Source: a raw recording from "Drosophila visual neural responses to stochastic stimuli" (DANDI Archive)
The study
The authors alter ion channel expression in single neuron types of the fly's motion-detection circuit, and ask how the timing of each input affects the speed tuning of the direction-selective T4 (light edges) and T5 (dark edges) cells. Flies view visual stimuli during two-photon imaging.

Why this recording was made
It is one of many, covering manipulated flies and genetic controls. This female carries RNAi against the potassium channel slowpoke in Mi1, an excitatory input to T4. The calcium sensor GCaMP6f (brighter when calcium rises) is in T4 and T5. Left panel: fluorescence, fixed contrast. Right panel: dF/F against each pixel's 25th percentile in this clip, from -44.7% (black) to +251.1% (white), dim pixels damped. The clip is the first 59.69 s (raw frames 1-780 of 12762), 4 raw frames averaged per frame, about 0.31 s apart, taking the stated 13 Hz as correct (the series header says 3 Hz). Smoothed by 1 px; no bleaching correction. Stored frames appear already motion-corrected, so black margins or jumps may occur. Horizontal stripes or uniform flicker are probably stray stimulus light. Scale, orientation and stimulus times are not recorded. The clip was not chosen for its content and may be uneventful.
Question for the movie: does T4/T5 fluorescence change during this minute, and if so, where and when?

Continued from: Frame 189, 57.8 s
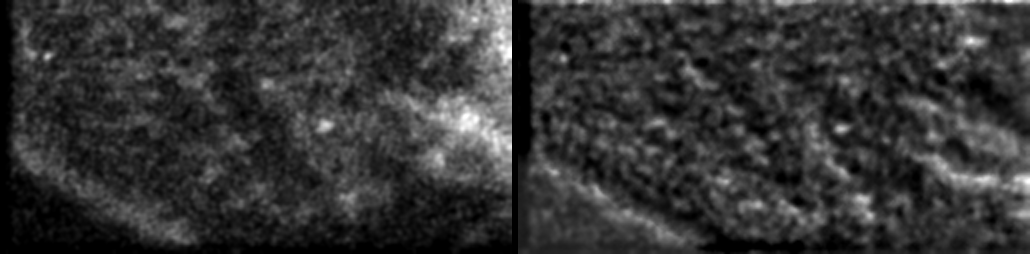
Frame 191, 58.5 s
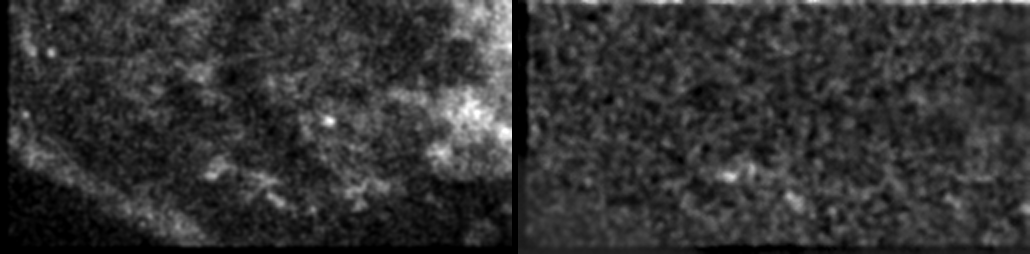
Two small groups of T4/T5 processes probably raise their calcium as the brain springs back from the 57.8 s push and the scene brightens again. By 58.2 s the dense neuropil and round profile are compact again, and the strips of dF/F gain have collapsed to a faint line along the neuropil's lower border, probably residual shift, so that push still reads as movement.

Near the lower tissue edge, on the outer-rim side of the mid-tissue point, two compact spots stand out at 58.2 s in both fluorescence and dF/F, roughly doubling there. At 58.5 s one broadens into a small cluster while the other weakens. They last across two frames with the neuropil in place and no clear dark partner. They also lie where the sequence of 10.2 to 10.5 s began, about 48 s earlier, again early in a rise of the even glow. That recurrence makes a response to a light edge, probably in T4, much likelier than chance refocusing, although fine processes sharpen at the same moment and a new focal depth could add to the brightness.

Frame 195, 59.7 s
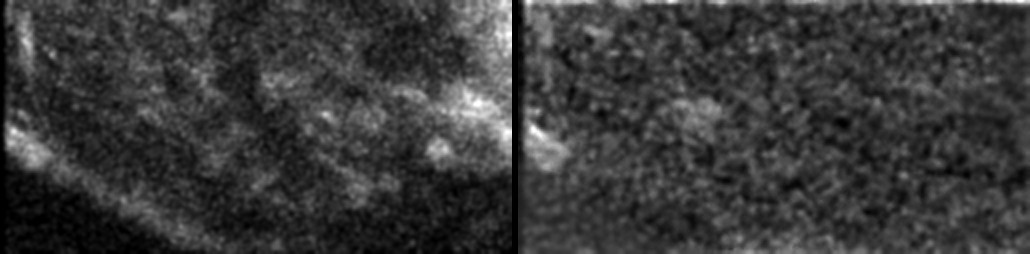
T4/T5 processes raise their calcium in sequence here, and the sequence repeats one seen earlier, which makes it a convincing response. The gain from 58.5 s does not simply fade. It broadens and lies farther from the lower tissue edge at 58.8 s, peaks as a compact spot with weaker neighbours at 59.1 s, then lies farther along the same band at 59.4 s and is a dim, diffuse patch by 59.7 s. The advance takes about 1.5 s and follows closely the route of 10.2 to 11.7 s, in the same direction, while the dense neuropil and round profile largely hold their places. A tilting focal plane would hardly repeat the same path 48 s later.

The even glow is rising, as it was then, so a light edge is probably sweeping over the retinotopic array, and T4 is the expected responder. Two other flies with the same RNAi show waves in this direction at 58.8 to 59.7 s.

A second gain grows at one end of the outer rim from 59.4 s and roughly doubles it by 59.7 s. Fine structure softens, so a shift may contribute, but this rim end also rose with the brightening scene at 32.6 to 36 s, so calcium in labelled axons or dendrites is plausible. One pass in one fly still cannot reveal the effect of Mi1 knockdown.

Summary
T4 and T5 compute motion direction by comparing inputs from neighbouring points in visual space; in other work, Mi1 is a major input to T4 (PMC6338461). Loss of slowpoke should alter Mi1's repolarization, and so the timing of that excitation. GCaMP6f reports the calcium that follows in T4/T5.

Three signals overlap. First, an even glow, present even where there is no tissue, rises at about 8 to 13, 32 to 37 and from 56.5 s and falls at 20 to 25 and 44 to 49 s. It is probably screen light and suggests light and dark edges crossing by turns about every 12 s; the other five recordings share this timing. Second, small groups of T4/T5 processes light up in sequence during four of these five changes. Third, the brain is clearly displaced at 7.7, 12.0 to 12.3, 15.7, 18.8, 26.5, 29.2, 32.0, 38.8, 45.2 and 57.8 s, usually recovering in 0.3 to 0.6 s. Muscle contraction is a probable cause.

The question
Yes. Local T4/T5 fluorescence rises as the scene brightens or darkens. At 10.2 to 11.7 and 58.2 to 59.7 s the gain advances from the lower tissue edge along a band beside the outer rim, by the same route both times. At 34.2 to 35.4 and 46.8 to 48.0 s it runs the other way, toward that edge, in a neighbouring band farther from the rim. Local gains are mostly 50 to 130%, reaching about 190% at 35.4 s. The rising glow points to T4 for the light sweeps and the falling glow to T5 at 46.8 s, but the sensor does not separate them. The darkening at 20 to 25 s brings no clear wave.

The largest changes around the dense neuropil and round profile (for example 15.7, 29.2 and 57.8 s) are better explained by movement, and the even 30% rise in dF/F at 13 to 20 and 37 to 44 s by stray light. Other flies with the same RNAi respond much more strongly at the same times, so the weakness here cannot be put down to the Mi1 knockdown.

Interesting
1. Waves in opposite directions use neighbouring bands. This fits lobula plate layers, each receiving T4/T5 of one preferred direction (PMC6361130). Confident that the waves are responses, moderately confident of layers. Test: align all repeats to the stimulus log, and map the preferred direction of each pixel.

2. The mid-tissue point, the tissue between it and the dense neuropil, and the neuropil itself brighten slowly at about 5 to 7, 23 to 28 and 50 to 56 s, always while the screen is probably dark. Sustained calcium in darkness could do this, as could a depth change tied to the stimulus. Low confidence in either. Test: a calcium-insensitive red marker, and long dark and bright periods.

3. Pushes are irregular and sparser after 32.0 s, and several come while the glow is steady, so moving edges are unlikely to cause them all. Confident of movement, unsure of its source. Test: film the legs and proboscis. Because movement could contaminate speed-tuning measurements, compare its frequency between genotypes.

